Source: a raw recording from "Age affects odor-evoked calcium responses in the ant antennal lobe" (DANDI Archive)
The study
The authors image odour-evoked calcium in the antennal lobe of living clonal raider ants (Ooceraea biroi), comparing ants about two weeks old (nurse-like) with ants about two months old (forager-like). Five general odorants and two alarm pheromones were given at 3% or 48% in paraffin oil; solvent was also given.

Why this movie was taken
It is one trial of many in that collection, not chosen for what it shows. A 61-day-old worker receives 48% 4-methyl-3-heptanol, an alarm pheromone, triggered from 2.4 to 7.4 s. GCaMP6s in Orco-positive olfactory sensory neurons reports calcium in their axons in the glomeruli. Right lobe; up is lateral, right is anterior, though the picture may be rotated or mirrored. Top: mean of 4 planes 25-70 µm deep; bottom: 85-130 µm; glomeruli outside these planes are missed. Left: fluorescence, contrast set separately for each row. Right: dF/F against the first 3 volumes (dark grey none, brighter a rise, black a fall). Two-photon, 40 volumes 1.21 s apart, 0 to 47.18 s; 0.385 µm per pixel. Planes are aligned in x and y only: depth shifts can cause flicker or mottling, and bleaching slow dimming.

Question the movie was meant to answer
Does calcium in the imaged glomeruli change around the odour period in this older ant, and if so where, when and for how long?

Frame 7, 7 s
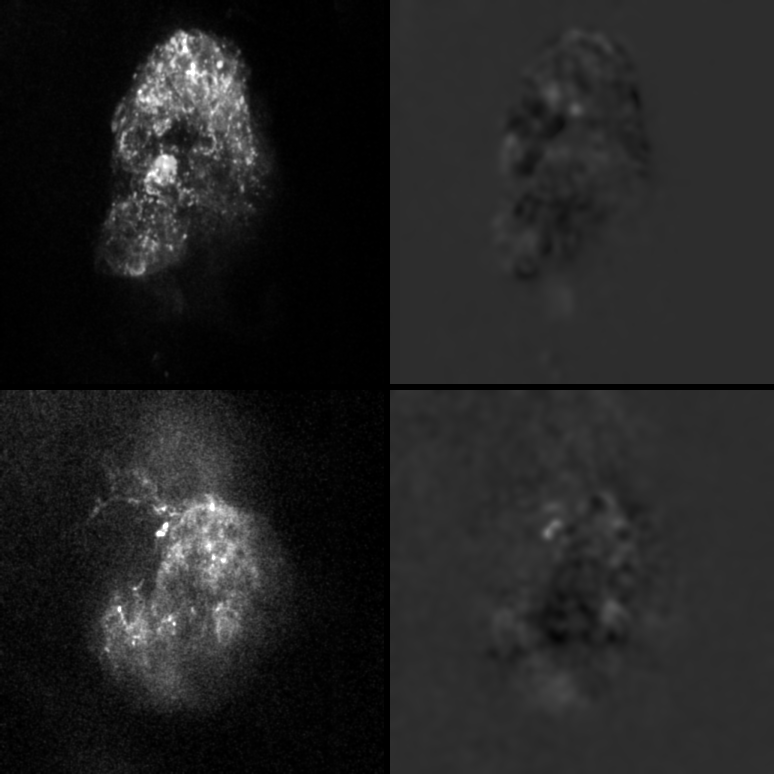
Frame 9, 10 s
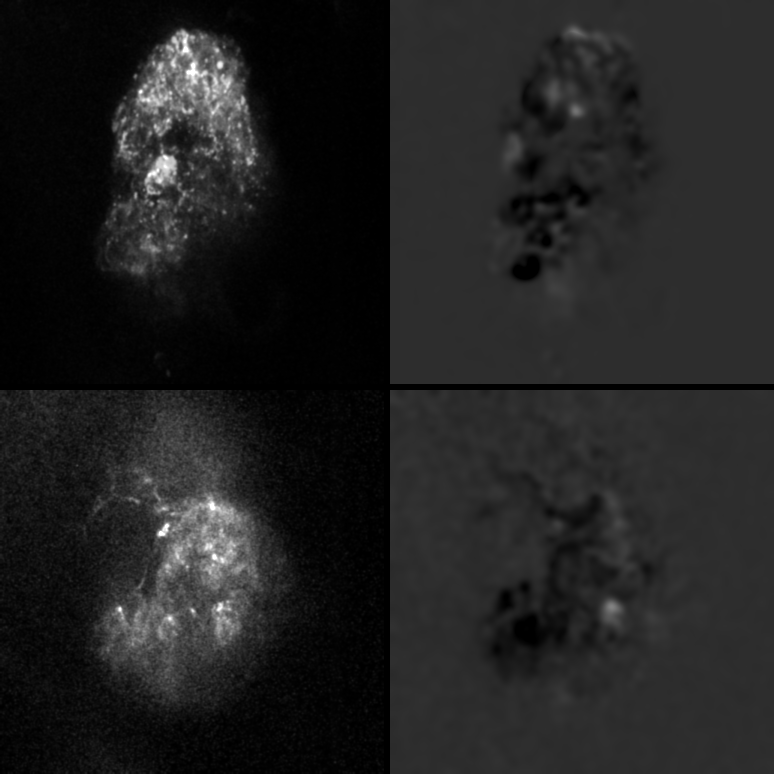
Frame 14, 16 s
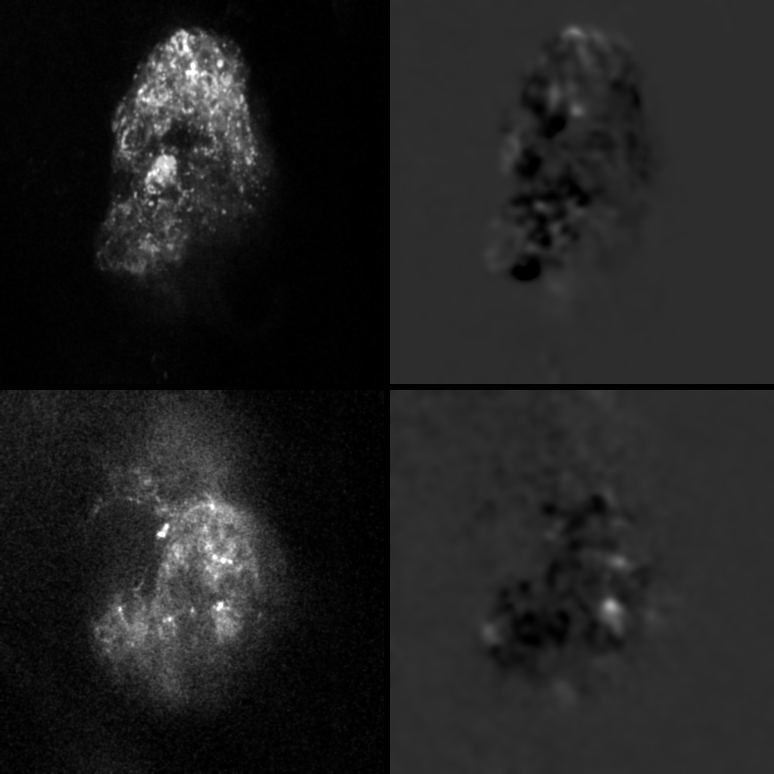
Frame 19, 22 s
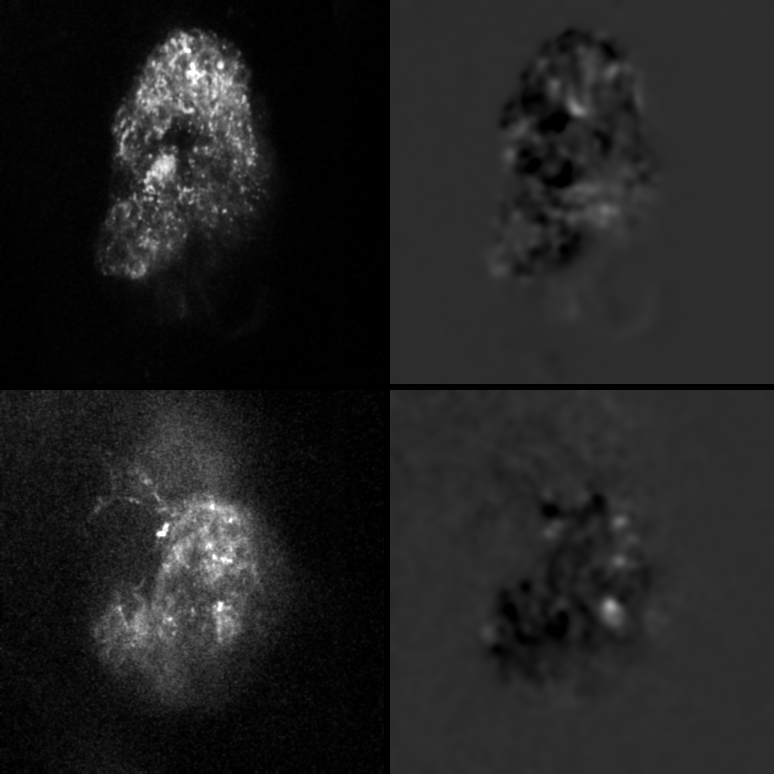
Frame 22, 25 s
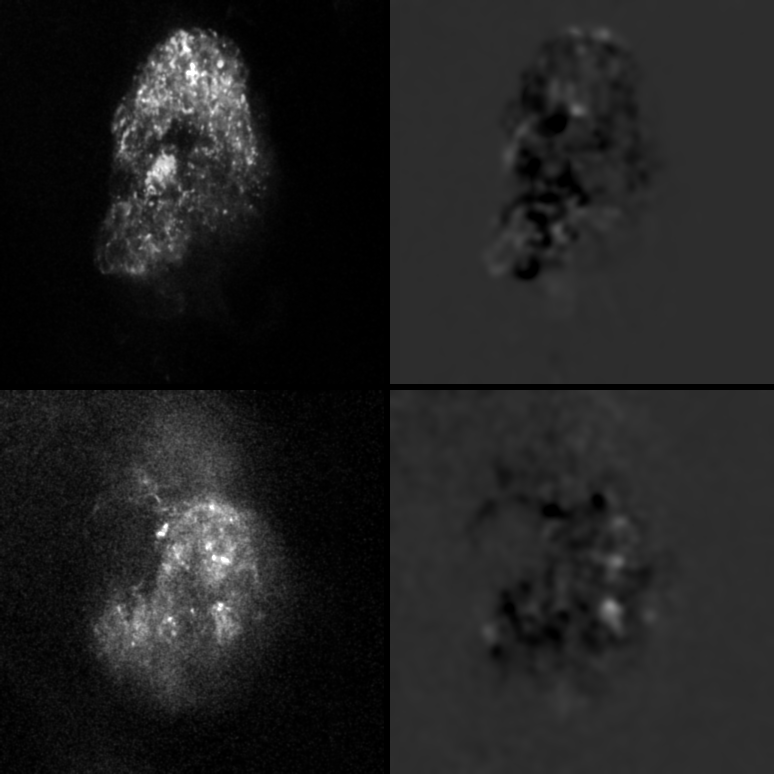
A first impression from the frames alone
One compact deep spot has a slow rise, plateau and decline after the pheromone. Seen: the lateral end of one glomerulus begins to brighten at 6-7 s. It nears 40% by 10 s, holds around 50-60% from 16 to 24 s apart from a dip at 19 s, and declines to about 12% at 47 s. It survives several swings of the shallow tissue that reshape everything around it, so reversible rocking alone does not explain it. Known: GCaMP6s usually decays within a few seconds of brief firing, so a calcium origin needs continued entry from lingering odour or slow receptor deactivation. Inference: this could be a late, slowly clearing alarm-pheromone response in very few axons. A lasting depth offset that drifts remains a serious alternative, because the sharp dips at 29, 39 and 41 s are shared with neighbouring tissue.

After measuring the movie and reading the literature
Alarm scent lights one deep antennal-lobe spot
After an alarm pheromone puff, one small deep spot in one older ant's smell centre brightens within seconds and stays bright for over half a minute; it brightens again at the matching place in that ant's repeat trial, so it is probably a real odour response of a kind the authors already reported, although depth motion cannot be fully excluded.

What could not be done comes first: the unaveraged planes, z registration and solvent trials were not available, so depth and odour dependence remain indirectly tested, in one ant.

The spot is real in the pixels. It is flat for five volumes, clearly above the rest of the lobe from 8.5 s, and near +120% at 15-28 s. It keeps about 62% of its peak at the end. The first reader's 50-60% and 12% match the display's damped change panel; the last value also falls in a lobe-wide dip.

Could projection or display have made it? Scaling and damping only shrink it, and it appears in the linearised fluorescence. But each row averages four planes 15 um apart, aligned only in x and y, so a depth shift could bring a bright terminal in. The deep lobe changes lastingly at frame 9, five surrounding components fit 79% of the trace, and late dips are shared. Some distant pixels exceed the spot at frames 6-7.

Three results favour calcium. The spot leads the lobe's step by a volume. None of 45 bright baseline puncta gains more than 23%. And baseline anatomy, with the spot masked, predicts its place in the repeat trial to 4.5 px; a random lobe pixel has an equal rise nearby with probability 0.005. That is 1 of 1 informative repeat. The 3-hexanone trial also shows a strong peak 5-6 px from prediction, but the lobe is so broadly active that chance is 7-14%. Three other ants could not be registered, so they count neither way. I put calcium at about 83% and a depth offset at about 15%.

The interpretation is partly right. A sustained odour response is likely. 'Late' is ordinary for this rig: the authors use frames 1-5 as pre-response baseline and frames 9-14 as peak, though onset is one or two volumes later than in the repeat trial. 'Very few axons' is untested; a small glomerulus or its edge would look the same. An anterior site responds too.

The spot may be PG_b or PG_a, which the paper reports respond to both odours in old ants; this is inference. The source paper, the nearest I opened, plots such time series, integrates to frame 40 and notes slower decline of PG_b's 3-hexanone response in old ants. Prolonged calcium after odour offset is known in fly sensory axons. Why it lasts is untested. Within the 3-hexanone trial this spot keeps more of its peak (52-58%) than most of 21 peaks (median 12%), so common odour clearance alone is not enough unless sites differ in sensitivity. What remains new is small: one slow decay in one ant.

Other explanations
Lasting depth offset bringing a bright terminal into the averaged planes, about 15%. For: lasting lobe change at frame 9 and later drift; five-component fit; shared dips; frame 8 is slightly less baseline-like than frames 1-6. Against: rise clear one volume before the step; 45 of 45 baseline puncta stay at or below +0.23; recurrence at the predicted place in the repeat trial. Ant movement triggered by the odour could recur too, so recurrence is not decisive.
Non-odour or airflow response, about 2%. For: no solvent trial offered. Against: Methods say each ant showed constant baseline to paraffin oil first.
Bleaching, saturation or display scaling, under 1%: wrong sign, and seen in linearised fluorescence.
Cause of persistence (all untested): lingering odour, slow receptor shut-off, GCaMP6s decay after strong entry, presynaptic modulation. In the 3-hexanone trial 21 local peaks keep a median 12% (range -15 to 78%) of peak at the end; this spot keeps 52-58%. So a common odour-clearance curve alone does not set decay, unless sensitivity or saturation differs between sites.
'Very few axons': not supported; a small glomerulus or its edge would look the same.

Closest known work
PMC11265976 (opened; source) is nearest: same line, odour, age and lobe; sparse PG_b/PG_a responses with time series, slower 3-hexanone decline in old PG_b. Left as new: only the slow decay of one spot to 4-methyl-3-heptanol in one ant, which the published curves may already show.
PMC5960692 (opened, passages): Drosophila ORN axons show odour-specific prolonged calcium after odour offset. Differs: fly, GCaMP1.3 for those axons, not an ant alarm pheromone study.
PMC11449909 and PMC3414785 (search abstracts only): pheromone duration coding and signal termination in moth and fly.
PMC2841603 (abstract only): Camponotus odour maps.
The group's earlier study (source's ref. 18): PMC10334690 was tried from memory and is not in the open collection, so not read.

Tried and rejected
Checks failed on my array-slicing slip; rerun as 14-15. Regressing out lobe components was inconclusive: one or two leave the plateau, five absorb it. Whole-map correlation of the two heptanol trials peaks at 0.51 with offset (-26,0), near the anatomical one (95th percentile of offsets 0.39), but the map includes the spot. Matching other ants by registration failed: places disagreed between window sizes; I withdraw '0 of 2 ants' as a negative. 3-hexanone as a locational replicate was downgraded after its chance rate came out at 7-14%. Exact decay constants were not fitted because shared dips would dominate; the repeat trial has a large movement at frames 31-32. One isolated punctum used as motion control fell about 0.2.

